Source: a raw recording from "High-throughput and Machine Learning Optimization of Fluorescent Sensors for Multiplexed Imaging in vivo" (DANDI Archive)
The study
A project to optimize genetically encoded calcium indicators and ask how well they report neuronal activity in vivo. Neurons in primary visual cortex of living mice expressed one green (eGCaMP2+ or jGCaMP7s) or red (jRGECO1a or jRCaMP1b) sensor, and several fields and depths per mouse were filmed by two-photon microscopy.

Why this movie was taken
It is one of many recordings in the collection, not chosen for what it shows, so it may be uneventful. Mouse EG010 (age listed as P90), site 1, field 1, 70 µm deep; neurons express eGCaMP2+, green, brighter as calcium rises with firing. Spontaneous activity, no visual stimulus. Left: fluorescence in gray, fixed contrast. Right: dF/F in the same field, against each pixel's 25th percentile in this clip, from -6.9% (black) to +50.4% (white), smoothed, dim pixels damped; fine flickering grain is noise. The clip is an excerpt (raw frames 2228-4027 of 9640, 30 Hz), 12 raw frames averaged per frame: 150 frames, 0.4 s apart, 0 to 59.6 s. Averaging hides faster changes. Motion and bleaching were not corrected. Spatial scale is not recorded; the picture may be rotated or mirrored.

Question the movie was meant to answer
Does eGCaMP2+ fluorescence change during spontaneous activity in this field, and if so where, when and by how much?

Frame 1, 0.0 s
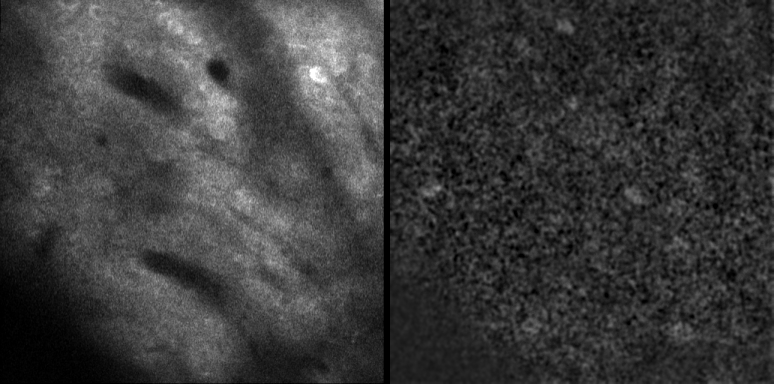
This is the superficial visual cortex of a living mouse, where neurons express eGCaMP2+, a sensor that brightens when calcium binds its calmodulin domain. When a neuron fires, voltage-gated channels admit calcium, which is then buffered and pumped out, so fluorescence outlasts each spike. At 70 µm the plane probably lies near the border between layer 1 and layer 2/3, where cell bodies begin to crowd into a dense felt of dendrites and axons, the neuropil. That fits the diffuse glow here and the ring-like somata clustered toward the upper edge, their nuclei dark as expected if the sensor stays in the cytoplasm. The sharp dark ovals and rods are probably blood vessels, which carry no sensor; the broader dim band and dark corner may be shadows of vessels nearer the surface. One compact, very bright cell may simply hold more sensor, since brightness alone does not show activity.

With no visual stimulus, the recording asks whether ongoing cortical activity raises calcium in single cells or across the neuropil. At this moment the network looks mostly quiet: dF/F is near baseline, with only a few soma-sized patches modestly raised. They could be neurons with slightly elevated calcium or still recovering from earlier firing, but one frame cannot separate this from noise or slight tissue movement.

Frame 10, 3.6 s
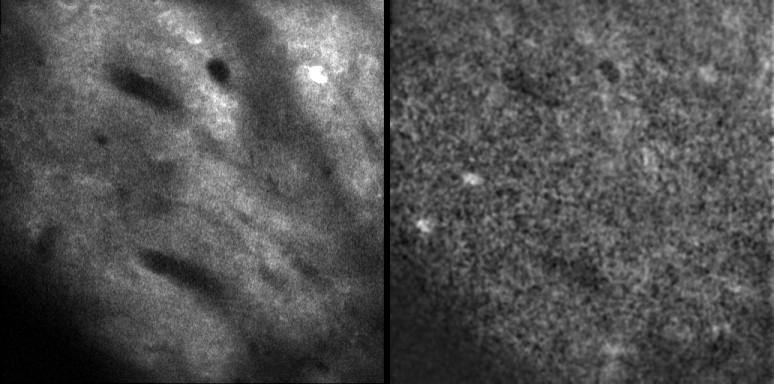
Individual neurons fire briefly at different moments, and the whole tissue brightens with them twice. At 1.2 s, compact signals appear in several places, during a modest field-wide rise that starts at 0.8 s. One soma lies below the elongated upper vessel and fades over about a second, as expected when calcium is cleared after a short burst. A cell at the upper edge brightens along with thin curved threads, probably its dendrites or passing axons. By 3.2 s the field is quiet again.

Within the next 0.4 s, dF/F rises by roughly 10% almost everywhere, with two soma-sized patches well above the rest. Many axons and dendrites active together would produce this, perhaps with a change in arousal. The vessels give no test of that: light from within their outlines rises by a similar fraction, probably because it comes from sensor-bearing tissue out of focus. Meanwhile the ring-like somata blur and the brightest cell fills in, so a small shift in depth, as when the mouse moves, could explain part of the rise.

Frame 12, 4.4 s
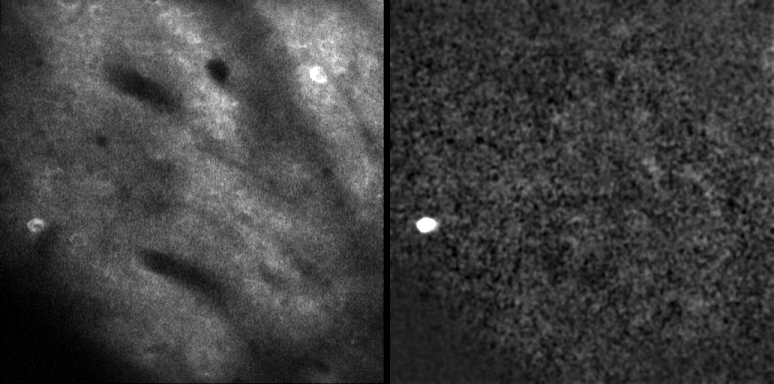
One neuron at the edge of the dark corner fires strongly, probably a burst of spikes. Its soma, one of the two patches already raised at 3.6 s, passes the +50% display limit by 4.0 s and stands out as a bright ring where almost nothing was visible before, so its resting fluorescence is low. Short branching processes light up with it, probably proximal dendrites that calcium entered as spikes spread back into them. By 4.4 s the ring is dimmer, though still above the limit, and the branches have faded. Thin dendrites often clear calcium faster than somata because they have more membrane per volume, but a slight focus shift could also hide them.

Two weaker soma-sized signals nearer the middle of the field appear at 4.0 s and are largely gone 0.4 s later. The widespread rise has also subsided as the long-bright cell regains a clear ring, which strengthens the case that tissue movement contributed to it. Movement alone hardly explains this neuron's large, lasting signal.

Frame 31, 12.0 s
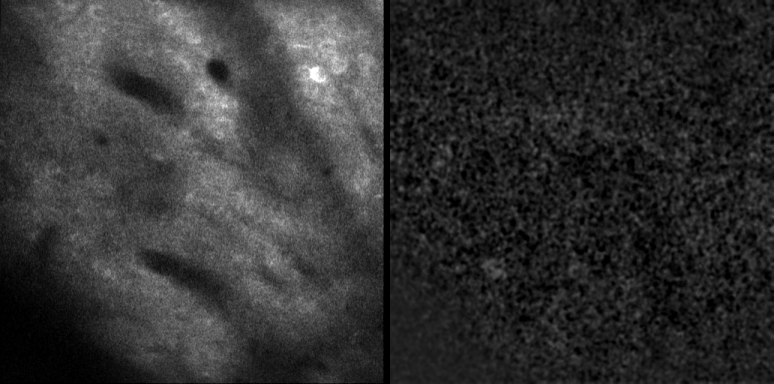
Neurons across the field fire mostly in separate, short episodes. At 4.8 s a neuron at the tip of the lower vessel passes +50% while the one beside the dark corner fades; by 5.6 s neither stands out. The dark-corner neuron then fires again, reaching about 40% at 6.0 s, passing the display limit at 6.4 and 6.8 s and returning to baseline by 7.6 s, so this is renewed calcium entry, not a slow tail. At 6.4 s the whole tissue rises by several percent and a bright streak appears beside a dark band along the lower vessel, which suggests slight movement; movement hardly explains a distant ring-shaped soma staying bright for about a second.

A cell at the upper edge is active at 8.0 and again at 10.8 s. Between them, at 9.2 s, a ring-shaped soma beyond the dim band passes +50% together with a weaker cell next to the long-bright one, and keeps residual calcium at 9.6 s. At 10.8 s a neuron beside the lower vessel, toward the dark corner, lights up with a short tapering process and a fainter one opposite, probably dendrites. It is brighter still at 11.2 s, and only a trace remains in the soma at 12.0 s.

Background dF/F also drifts lower, perhaps through less neuropil activity, although focus drift or bleaching could contribute.

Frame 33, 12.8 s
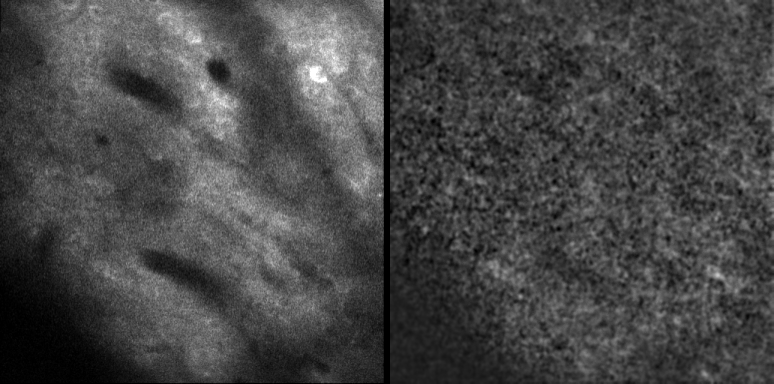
The whole tissue brightens again, possibly because calcium rises through much of the neuropil. dF/F stays at baseline at 12.4 s, then climbs within 0.4 s to about 8% across much of the tissue, most clearly in the lower half. Such breadth and speed could come from many axons and dendrites recruited together, perhaps by a change in arousal or a shared wave of cortical input.

Few cell bodies stand out. One small patch with a short tail brightens beyond the lower vessel, probably a soma or dendrite, while the neuron beside that vessel keeps only its faint residual signal.

Movement is an equal rival: a ring-like soma at the upper edge and a rounded one near the lower edge become easier to see, suggesting a small focus shift. The vessels keep their outlines, so any shift is slight. Whether the rise persists should help separate the two.

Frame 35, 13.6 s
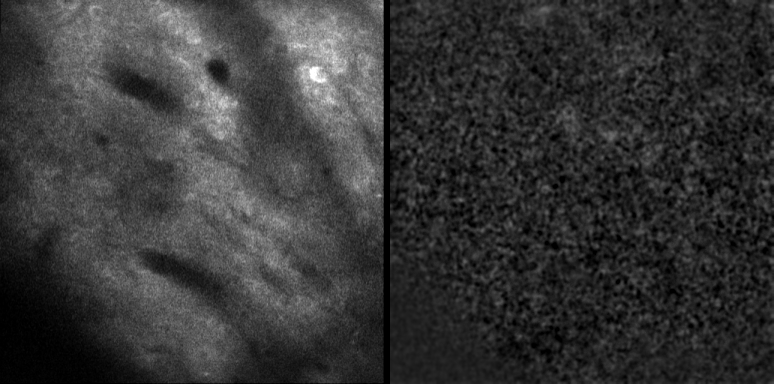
The field-wide rise collapses almost as soon as it appears, so it looks less like a sustained recruitment of the neuropil. By 13.2 s, dF/F has dropped across most of the tissue, and at 13.6 s it is near baseline. Several somata earlier took about a second to fade, whereas this signal is mostly lost within 0.4 s. A very brief, weak neuropil event remains possible, since small calcium loads in thin processes can clear quickly.

Tissue movement remains as plausible. At 13.2 s, tissue beyond the lower vessel dips locally, more easily explained by a focus shift than by calcium falling. The long-bright cell, however, keeps much the same notched outline through the rise and its collapse, so it gives no sign of a large change in depth.

The small tailed patch is gone too, and no neuron fires clearly; faint patches at 13.6 s barely exceed noise.

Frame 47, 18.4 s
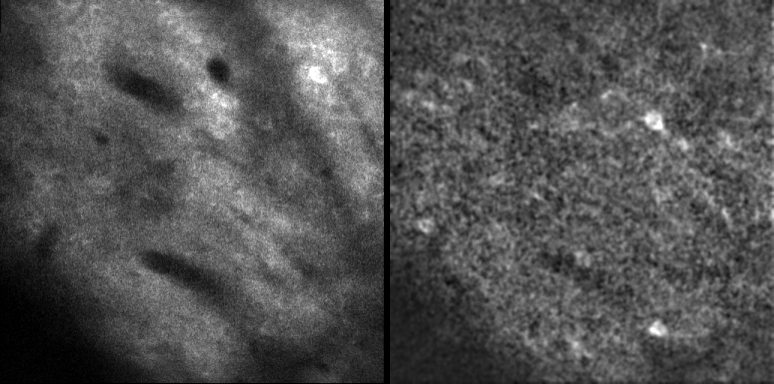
The cortex stays fairly quiet for about four seconds, then the tissue brightens as a whole. One soma-sized patch below the round vessel lingers from 14.4 to 15.6 s, probably a small calcium load from a few spikes. At 16.4 s a brief broad rise of about 7% brings moderate signals in the neuron beside the dark corner and in a cell beyond the dim band; only a trace of the first remains at 16.8 s.

By 18.4 s, dF/F is raised by about 12% across most of the sensor-bearing tissue, after a smaller rise at 18.0 s, and two compact somata stand out, one in the dim band and one well beyond the lower vessel. Their strong, local signals suggest that both neurons fired. A beaded line running from the first may be its dendrite or an axon, but it lies near the dim band's border, where a small shift could create a similar streak.

Movement again confounds the broad rise: the long-bright cell fills in slightly and the lower vessel shows paired dark and bright patches. Arousal could plausibly bring both movement and neuropil activity, so neither excludes the other.

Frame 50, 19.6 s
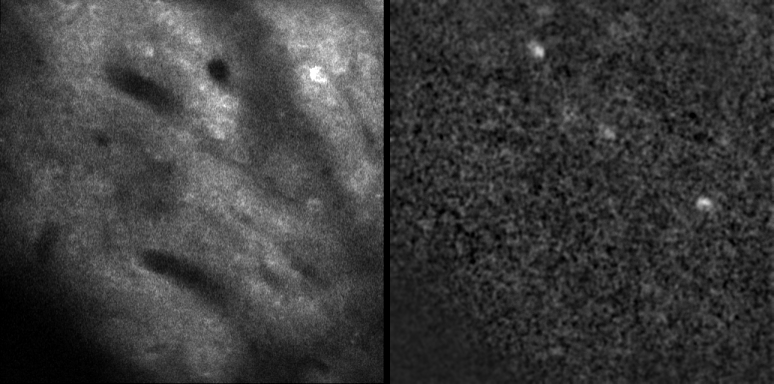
Neurons take turns firing as the broad rise fades. By 18.8 s the dim-band soma has weakened, while a neuron just above the elongated upper vessel brightens strongly with a short tapering process, probably a proximal dendrite, and a cell across the dim band lights up too. The first stays bright at 19.2 s, when another neuron, toward the far end of the dim band, passes +50%. These also appear in raw fluorescence, so they are probably real spike bursts rather than a low-baseline artefact. By 19.6 s the two strongest are much dimmer but still raised, consistent with calcium being cleared.

A short straight segment in the dim band is bright at 18.8 s and then disappears. It lies slightly off the beaded line, so it may be a separate process, and whether that line belongs to the dim-band neuron remains unsettled.

The tissue-wide signal declines over about a second, less abruptly than at 13.2 s, and the long-bright cell hardly changes. A brief neuropil response, with sparse neurons recruited around it, therefore remains plausible, though movement is not excluded.

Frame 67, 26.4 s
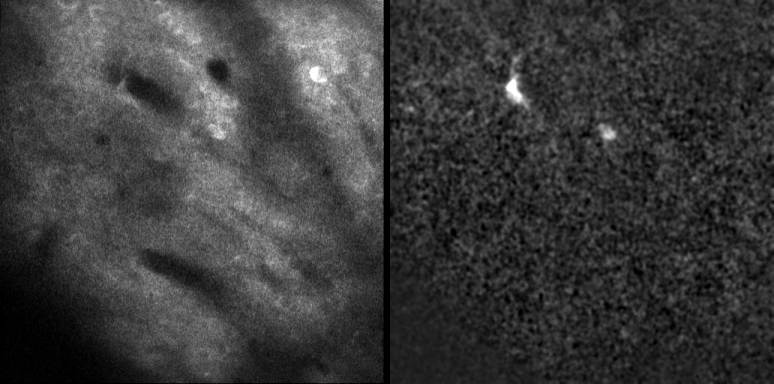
Single neurons fire one after another, with little tissue-wide signal around most of them. At 20.0 s the neuron at the tip of the lower vessel passes +50% as the tissue settles, and it is weak by 20.4 s. A modest broad rise at 20.8 s is followed by a clear response at 21.2 s in the soma below the round vessel. At 24.4 s the soma beyond the dim band, probably the one active at 9.2 s, lights up strongly during another slight rise.

A cell at the end of the elongated vessel farther from the round one brightens at 24.8 s with a long curved process, then more strongly from 26.0 s, reaching about +50% at 26.4 s as a compact body with tapering processes, probably proximal dendrites filled with calcium during a spike burst. It was almost invisible before, and the vessel's dim background exaggerates its dF/F. However, a new bright structure now crosses the vessel's end in raw fluorescence while the vessel stays put, so calcium entry is more likely than movement alone.

The soma below the round vessel fires again at 26.0 to 26.4 s. Two weak patches, near the dark corner and at the lower vessel's tip, recur at 23.2 s and fade by 24.0 s. Strong single-cell activity therefore does not require a tissue-wide rise.

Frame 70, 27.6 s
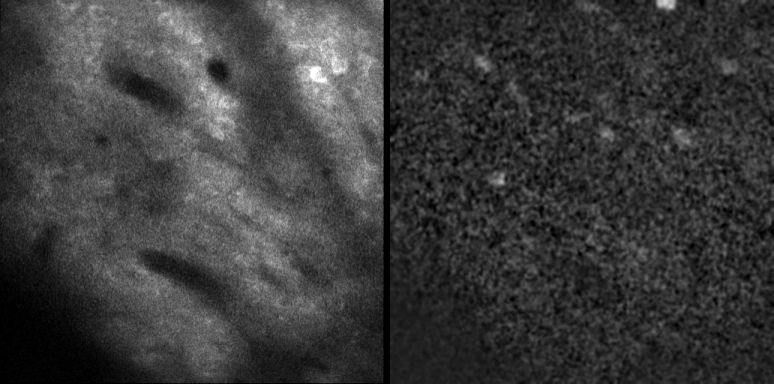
Many neurons now fire almost together, the most collective event so far. At 26.8 s, calcium rises in a cell at the upper edge, a neuron beside the long-bright cell and a soma far beyond the elongated upper vessel. Long thin processes light up too, probably dendrites or axons. By 27.2 s, a neuron just beyond that vessel's end and a soma across the dim band brighten strongly, as does a mid-field cell body with a straight process nearby. Staggered recruitment by shared input or arousal would fit.

The tissue-wide signal rises alongside to about 13%, then nearly vanishes by 27.6 s while several somata keep residual calcium and the upper-edge cell stays bright. Local dark and bright patches at the lower vessel and a change in the long-bright cell's shape suggest movement contributes, but it hardly explains so many distinct somata. Meanwhile, the vessel-end neuron decays to a trace over about a second, consistent with calcium clearance.

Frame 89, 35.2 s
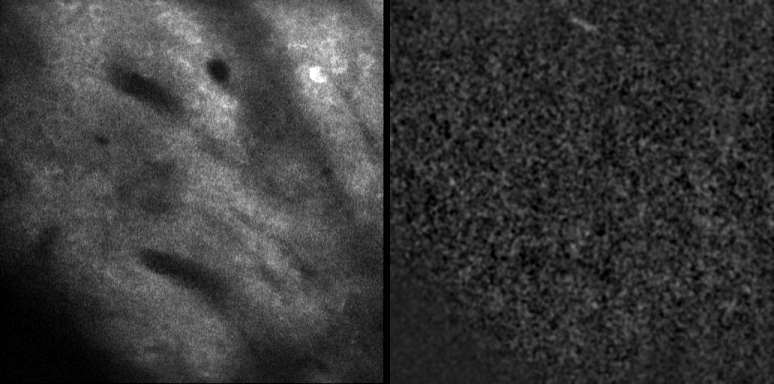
The network falls quiet, then a few neurons fire again during a modest tissue-wide rise. The residual signals of the collective event are gone by 28.8 s, when the neuron at the tip of the lower vessel responds alone, probably the one that burst at 4.8 and 20.0 s; it has cleared by 29.2 s. At 32.0 s a cell at the upper edge fires on its own.

At 32.8 s several soma-sized patches appear, including one above the elongated upper vessel and one between the lower vessel and dark corner with a thin trailing process. At 33.2 s two other somata, below the round vessel and toward mid-field, take over. A neuron beside the dark corner, probably the early repeat burster, rises at 33.6 s, passes +50% as a ring at 34.0 s and loses this signal by 34.8 s, matching its earlier clearance.

At 35.2 s only a short straight segment above the round vessel remains, probably a dendrite or axon whose soma lies outside the plane.

The broad rise, about 6 to 8%, lasts without a break from 32.8 to 34.0 s while different cells fire in turn. This favours neuropil activity somewhat over a momentary jolt of the tissue.

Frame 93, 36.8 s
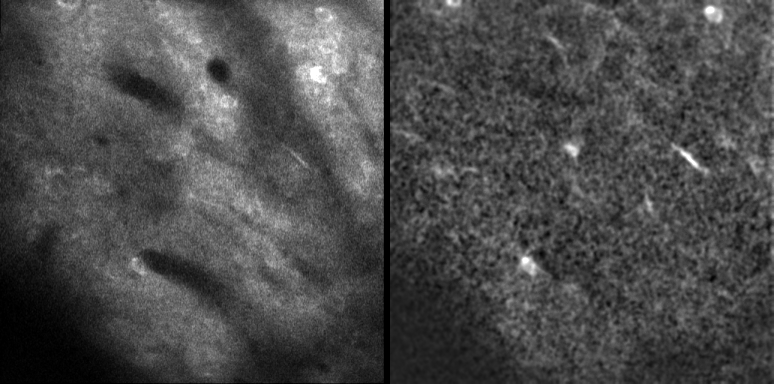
Neurons are recruited in quick succession, in a second collective event after the one at 26.8 s. The network is nearly silent through 36.0 s, except for a faint ring on the side away from the long-bright cell. By 36.4 s that neuron passes +50%, a mid-field soma fires, and separate thin processes light up, probably dendrites or axons. By 36.8 s the mid-field soma is still bright and other cells join: two at the upper edge, one a clear ring near the long-bright cell, and the neuron at the lower vessel's tip, probably the one active at 28.8 s. A straight process in the dim band also passes +50%, with no soma visibly attached; it lies where a segment lit up at 18.8 s, so it is probably the same dendrite or axon active again.

The tissue-wide signal grows over both frames while the vessels keep their outlines, so shared input or arousal driving neuropil and somata together is plausible, without excluding a small focus shift. The first neuron loses about half its signal within 0.4 s, in keeping with rapid calcium clearance after a brief burst.

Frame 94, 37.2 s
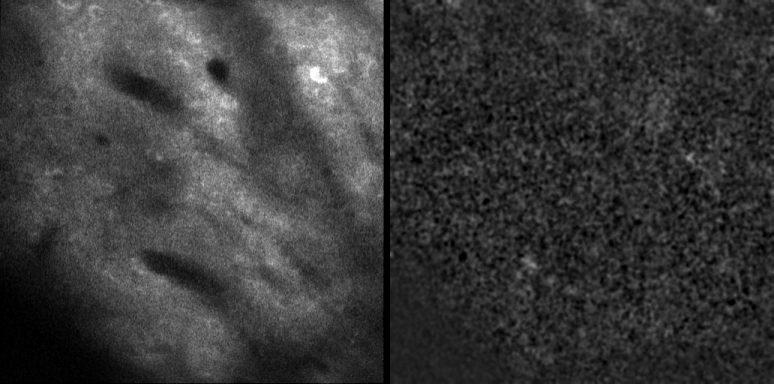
The second collective event ends almost everywhere within 0.4 s. The mid-field soma loses its signal, the two upper-edge cells fall to faint traces, and the neuron at the lower vessel's tip keeps only a weak patch. The straight process in the dim band drops from above +50% to a short, weak remnant. Calcium extrusion and buffering after brief bursts probably explain part of this, since thin processes can clear quickly and eGCaMP2+ was reported to decay about as fast as jGCaMP7f when tested with acetylcholine (PMC10441480). The residues mark sites that were just active, as expected for decaying calcium.

However, several somata earlier took about a second to fade, and here cells at different stages dim together. The broad rise collapses at the same moment, from nearly 10% to about 3%, and the long-bright cell's notch reopens, so a small focus shift may have hastened the loss, although the vessels barely move. So abrupt an end fits movement as well as it fits a brief shared drive.

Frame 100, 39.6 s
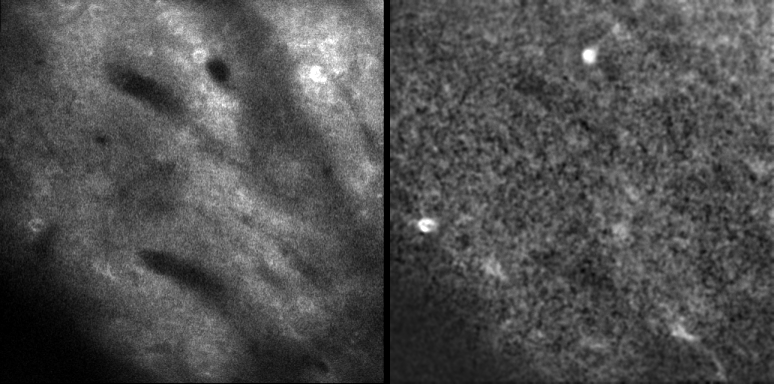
The cortex falls silent for about a second, then several neurons begin firing, in what may be the start of a third collective event. From 38.0 to 38.8 s no soma stands out and the residual calcium is gone. At 39.2 s a small patch near the lower edge brightens, probably a small calcium load from a few spikes, and it is weaker 0.4 s later.

By 39.6 s two somata pass +50%. One, between the elongated and round upper vessels, turns from nearly invisible into a clear ring. The other, a ring beside the dark corner, is probably the repeat burster, about 5.6 s after its last burst. A branched patch between the lower vessel's tip and the dark corner lights up where a neuron fired at 10.8 s, so it is probably that cell with its dendrites, and a long tapering process beyond the vessel brightens too.

The tissue-wide signal builds over both frames while the vessel outlines hold. Shared input or arousal could drive both, although a slight focus shift could still add to the broad rise; it hardly explains two such strong, separate somata.

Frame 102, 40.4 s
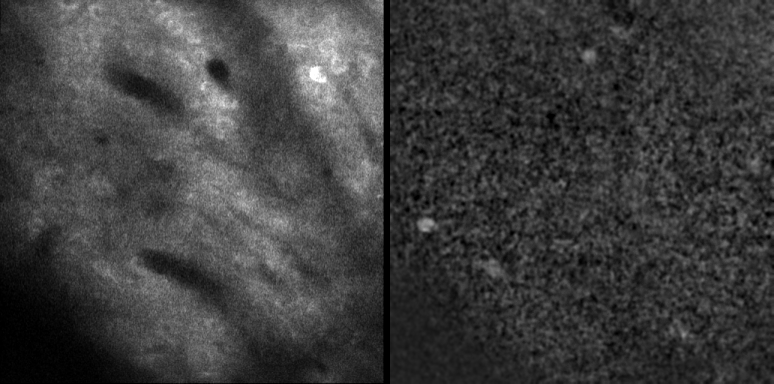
The two strongly firing neurons hold their calcium for another 0.4 s, then clear most of it, and the activity does not spread. At 40.0 s the soma between the upper vessels and the repeat burster both remain above +50%, the burster filling in more, so calcium entry may have continued there. By 40.4 s both are weak but distinct residues, as expected when extrusion and buffering follow a burst. The display limit hides when their decline began.

The branched patch near the lower vessel's tip also fades to a remnant. Beyond that vessel, the thin part of the tapering process is fainter by 40.0 s, before its thicker part, consistent with faster clearance in fine dendrites.

The tissue-wide signal already subsides at 40.0 s, while the somata stay bright, so their signals do not simply follow it. It drops further at 40.4 s, but the long-bright cell keeps the same notched outline, so nothing there points to a change of focus. The third collective event I suggested did not develop.

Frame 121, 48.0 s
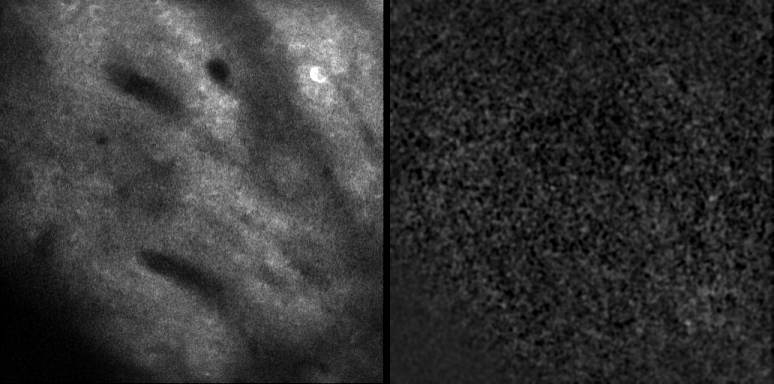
The network falls mostly silent, broken by one strong burst. The repeat burster first rises again to nearly 40% at 40.8 s, with a weaker soma beyond the lower vessel, and both are gone by 41.6 s.

At 43.2 s a soma well beyond the lower vessel, on the side away from the dark corner, passes +50% with fine branches radiating from it, probably dendrites into which spikes spread back. The branches have faded by 43.6 s while the soma stays above the limit, consistent with faster clearance in thin processes. The soma is still bright at 44.0 s and clears by 45.2 s, as calcium is extruded and buffered. It also appears as a small bright body in raw fluorescence, and the vessels hold still, so a spike burst is much more likely than movement.

Its onset falls within a modest broad rise, from 42.8 to 43.6 s, but the soma outlasts it: at 44.0 s the surrounding tissue is back at baseline. The burster shows only weak signals from 43.6 to 44.8 s, and a slight broad rise at 46.8 s recruits little more than weak patches at the upper edge. By 48.0 s faint traces barely exceed noise.

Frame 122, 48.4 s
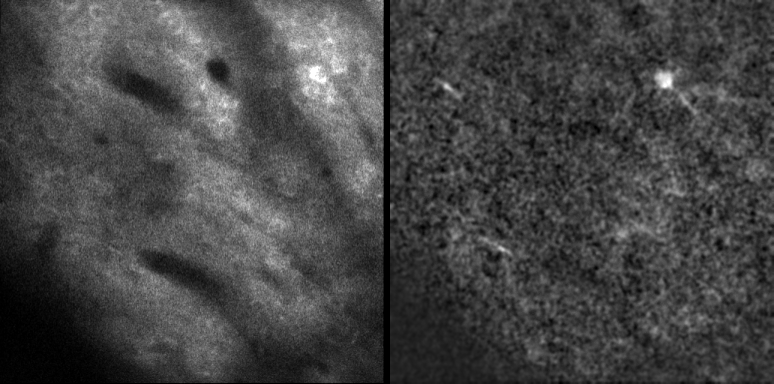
A neuron in the dim band fires out of near-silence, while the surrounding tissue brightens modestly. Its compact soma goes from no detectable signal to near the display limit within 0.4 s, so it probably fired several spikes close together. It lies clearly apart from the dim-band cell active at 18.4 s, so it is a different neuron. A short, straight process lies just beyond the soma, in line with it but across a small gap; it could be a dendrite filled by back-propagating spikes. It does not lead toward the unattached process seen in this band at 36.8 s, whose parent cell stays unknown. The soma is hard to pick out in raw fluorescence, so the band's low baseline probably enlarges its dF/F.

Two separate thin segments, one beyond the elongated upper vessel and one at the lower vessel's tip, also light up without somata, probably axons or dendrites crossing the plane.

The broad rise remains ambiguous: the vessels hold still and the long-bright cell fills in only slightly, but a small focus shift may still contribute.

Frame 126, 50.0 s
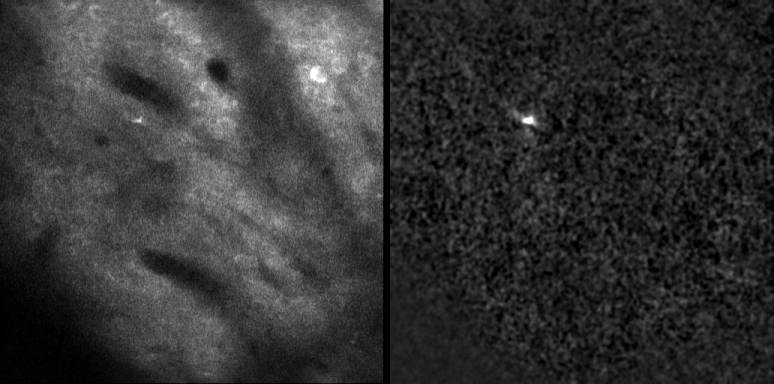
A compact structure just below the elongated upper vessel takes up calcium strongly while the rest of the network falls silent. The dim-band soma loses most of its signal by 48.8 s, as weak patches appear briefly at the end of the elongated vessel nearer the round one and beyond the dim band, and all are gone by 49.2 s. The thin segment at the lower vessel's tip fades over the same interval, consistent with small loads being cleared.

At 49.6 s the new structure first lights up as a thin streak, then becomes thicker and brighter by 50.0 s, passing +50%. Calcium entry therefore probably continued for several hundred milliseconds. It is smaller and more angular than most somata here and has short, faint extensions, so it may be a dendritic branch point or a grazed cell body; a local dendritic spike is possible but unproven.

It is clearly visible in raw fluorescence and the vessels hold still, so movement is an unlikely cause. Tissue-wide dF/F meanwhile drops below its 48.4 s level, so this strong event occurs without a broad rise.

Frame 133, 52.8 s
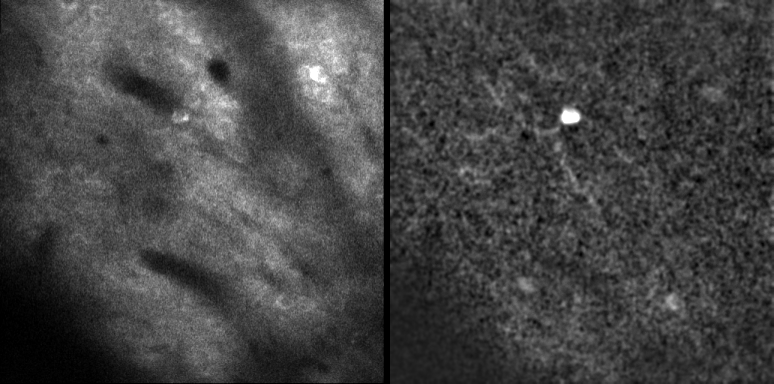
A neuron at the end of the elongated upper vessel nearer the round one fires strongly after nearly three seconds of quiet. Its soma passes +50% at 52.8 s, with no signal 0.4 s earlier. It is not the cell active at 26.4 s, which sits at the vessel's opposite end, but probably the one seen below this vessel at 1.2 s. A curved process leaves the soma, while a longer, beaded one runs toward mid-field across a small gap. These are probably dendrites filled with calcium by back-propagating spikes, although axons of other cells remain possible, especially for the fainter segments farther away.

The compact structure from 50.0 s falls to a trace by 50.4 s and is gone by 50.8 s, faster than most somata here. This favours a small dendritic compartment over a cell body, without proving it.

Weak soma-sized patches beside and beyond the lower vessel accompany a modest tissue-wide rise. The vessels hold their outlines, but the long-bright cell looks more compact, so movement may contribute to that broad rise; it hardly explains the new soma.

